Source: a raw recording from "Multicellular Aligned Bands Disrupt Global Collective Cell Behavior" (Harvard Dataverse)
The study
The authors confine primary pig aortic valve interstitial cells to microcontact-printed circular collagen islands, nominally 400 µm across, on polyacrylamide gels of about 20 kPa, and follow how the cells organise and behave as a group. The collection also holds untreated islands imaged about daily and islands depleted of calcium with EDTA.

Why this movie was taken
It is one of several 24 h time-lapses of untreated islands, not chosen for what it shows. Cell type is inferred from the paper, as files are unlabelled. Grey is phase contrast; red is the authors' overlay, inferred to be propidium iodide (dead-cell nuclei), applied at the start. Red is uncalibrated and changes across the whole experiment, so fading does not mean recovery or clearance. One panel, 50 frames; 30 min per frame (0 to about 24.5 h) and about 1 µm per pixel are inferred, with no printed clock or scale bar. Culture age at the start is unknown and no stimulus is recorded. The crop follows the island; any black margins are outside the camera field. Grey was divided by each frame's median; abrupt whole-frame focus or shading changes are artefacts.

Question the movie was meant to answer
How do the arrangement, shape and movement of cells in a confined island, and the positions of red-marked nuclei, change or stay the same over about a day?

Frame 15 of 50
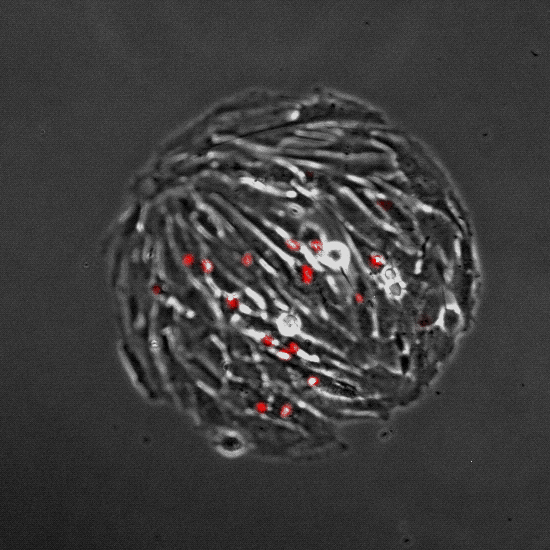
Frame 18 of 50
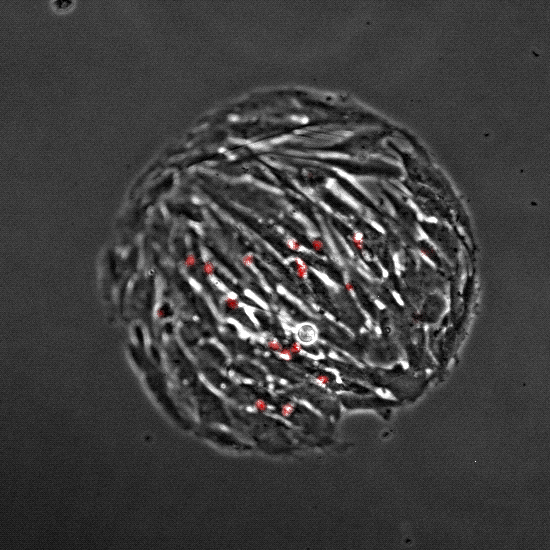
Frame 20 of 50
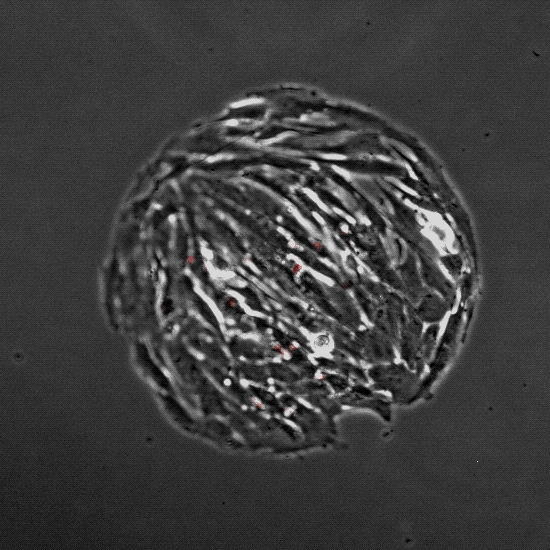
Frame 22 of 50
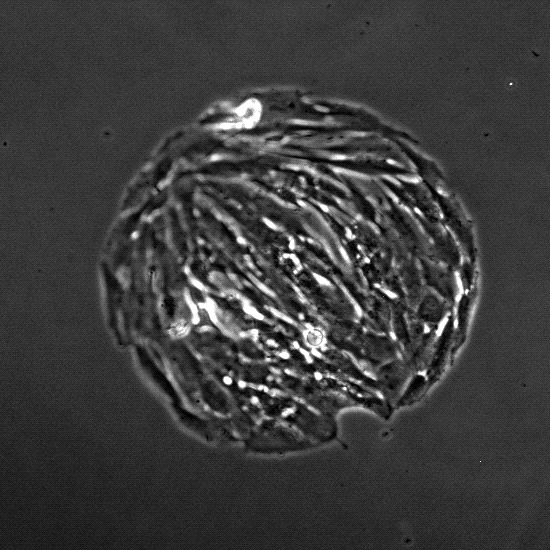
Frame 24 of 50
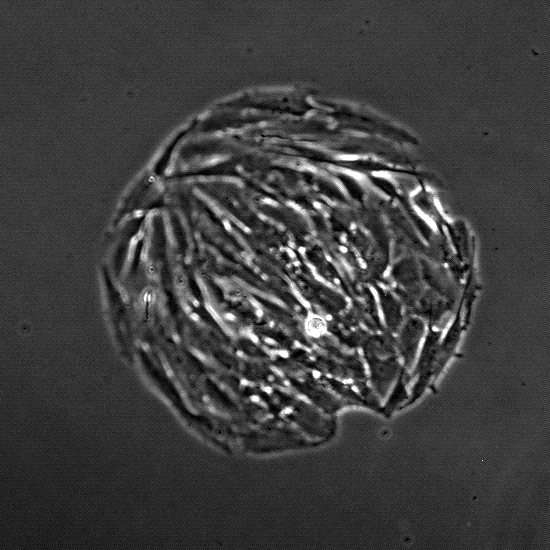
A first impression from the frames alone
Two-way rim stream has no matching interior return flow. The notes record rim features leaving the band's upper-left end both counterclockwise and clockwise for most of the day, so net rotation nearly cancels. A source at one end and a sink at the other need cells to return along the band, or addition at the source and thinning, piling or loss at the sink. Yet the central and lower propidium iodide (PI) remnants stay within about 20 µm of their sites. Either the dead nuclei sit beneath a living layer that slides over them, or the rim stream is fed by division and widening rather than by recirculation. An orientation dipole in a confined active nematic could give a double vortex, but half of that flow is not seen here.

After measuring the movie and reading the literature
The island's middle drifts against its rim streams
In this one round patch of valve cells, image texture along the edges moves from upper left to lower right, while in much of the middle it moves the other way, so the claim that nothing returns through the middle does not hold for the average motion.

Two needed tests are missing. No individual cells were tracked, and there is no depth information. What follows is motion of image texture averaged over time, which could hide cells moving both ways in one lane.

The first reader saw rim cells leaving the upper-left end of the band in both directions, with no flow back through the interior. The rim half holds: kymograph tracks slope oppositely on the two sides, and velocity maps over frames 15-50 give 2.4 px/frame counterclockwise on the left rim and 2.6 clockwise on the right/top.

The interior half does not hold in the average. In frames 15-50, 80% of 69 overlapping interior vectors point to the upper left, median 0.76 px/frame. The lane through the centre and upper-right of the band moves that way in 6 of 7 time blocks. The result survives without registration and without background subtraction, and shuffled frames lose it. A double-vortex mode is the largest fitted, 30% of power, though the permutation null ignores overlap between windows.

Several measurements limit this. The lower-left interior is nearly still, and its rim stream is positive in 5 of 7 blocks. First and second halves of the movie correlate only 0.46, and 56% of the power is unexplained. Lag-2 PIV gave almost no confident vectors. Flow across the middle balances to about 70%, with no confidence interval, and the fits show convergence at the upper left and centre rather than zero divergence. So one return loop is well supported, the second is weak, and closure is not shown. Division may supply the remainder.

The remnants are ambiguous. Six of 8 moved less than 20 px in frames 1-20, as the reader said; 2 moved 23-24 px. Drift sign matches local flow in 7 of 8, but the flow windows include the remnants. Later the central cluster looks still. Partial sliding of living cells over dead nuclei remains open.

Of three other islands, 10-1 shows a weaker, uneven version; 13-1 and 1-2 are rotation-dominated. Island 1-2 is aligned yet rotates, against any simple rule that alignment produces the double vortex.

The source paper could not be opened; its title covers bands altering collective motion. The nearest opened result is antiparallel streams in groove-aligned endothelium; theory gives disc-spanning vortices around a defect. What is left is an unguided, circular, valve-cell case in one clear and one weak island. Mechanism is untested. Nuclear tracking with a z-stack would decide it.

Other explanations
1. Rim fed by division/widening with no return. Against: interior counter-motion, no positive divergence fitted at upper left. For: unmatched 30% of flux; rounded paired cells near the rim; divisions were not counted. Sole cause 0.1; contributor 0.45.
2. Living layer sliding over stationary dead nuclei. For: 6 of 8 remnants moved under 20 px, rms axis speed 0.65 vs 0.99 px/frame for texture, and the central cluster looks still in frames 37-45 while the movie flows. Against: drift sign follows local PIV in 7 of 8 (partly circular). Cannot be tested without depth; some slip 0.5, full decoupling 0.15. This rival is compatible with a return flow.
3. Drift, crop or processing artefact. Against: both signs coexist in the same frames, marks agree to under 0.2 px median, result unchanged unregistered or without background subtraction. 0.04.
4. Texture motion without net cell transport (halo, focus or shape change; back-and-forth shuttling). Averaging would hide individual cells moving both ways. 0.15; needs cell tracks.
5. Vertical recirculation. Single-plane images cannot exclude it; opposite flows sit in different lateral lanes. 0.1.

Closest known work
Nearest opened: PMC9120158, antiparallel endothelial streams 100-150 um wide along an alignment axis, with positions fairly constant in time. Same: opposing lanes along aligned cells. Differs: unconfined, alignment imposed by grooves, endothelium. PMC8791053 (opened), theory: a +1/2 defect in a bounded disc drives disc-spanning vortices; differs in no cells, one imposed defect, no-slip wall. PMC11285874 (opened): recirculation in confined aggregates, but vertical and radial. PMC8478414: abstract only. Duclos 2017/2018 seen only as references in PMC9120158. Left as new: opposed lanes with a partial return in an unguided, circularly confined valve-cell island, seen clearly in one island and weakly in a second.

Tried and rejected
Raw phase-correlation drift gave jumps inconsistent with gel marks. High z cut-off left 42 of 177 lag-1 and 1 of 177 lag-2 vectors. Registration of other movies saturated at +/-6 px and was discarded. Single-point remnant-versus-PIV comparison was noisy and several values disagreed. The zero-flow synthetic returned random vectors because background subtraction removes static texture, so it is not a noise floor. Time reversal is a consistency check, not independent evidence.

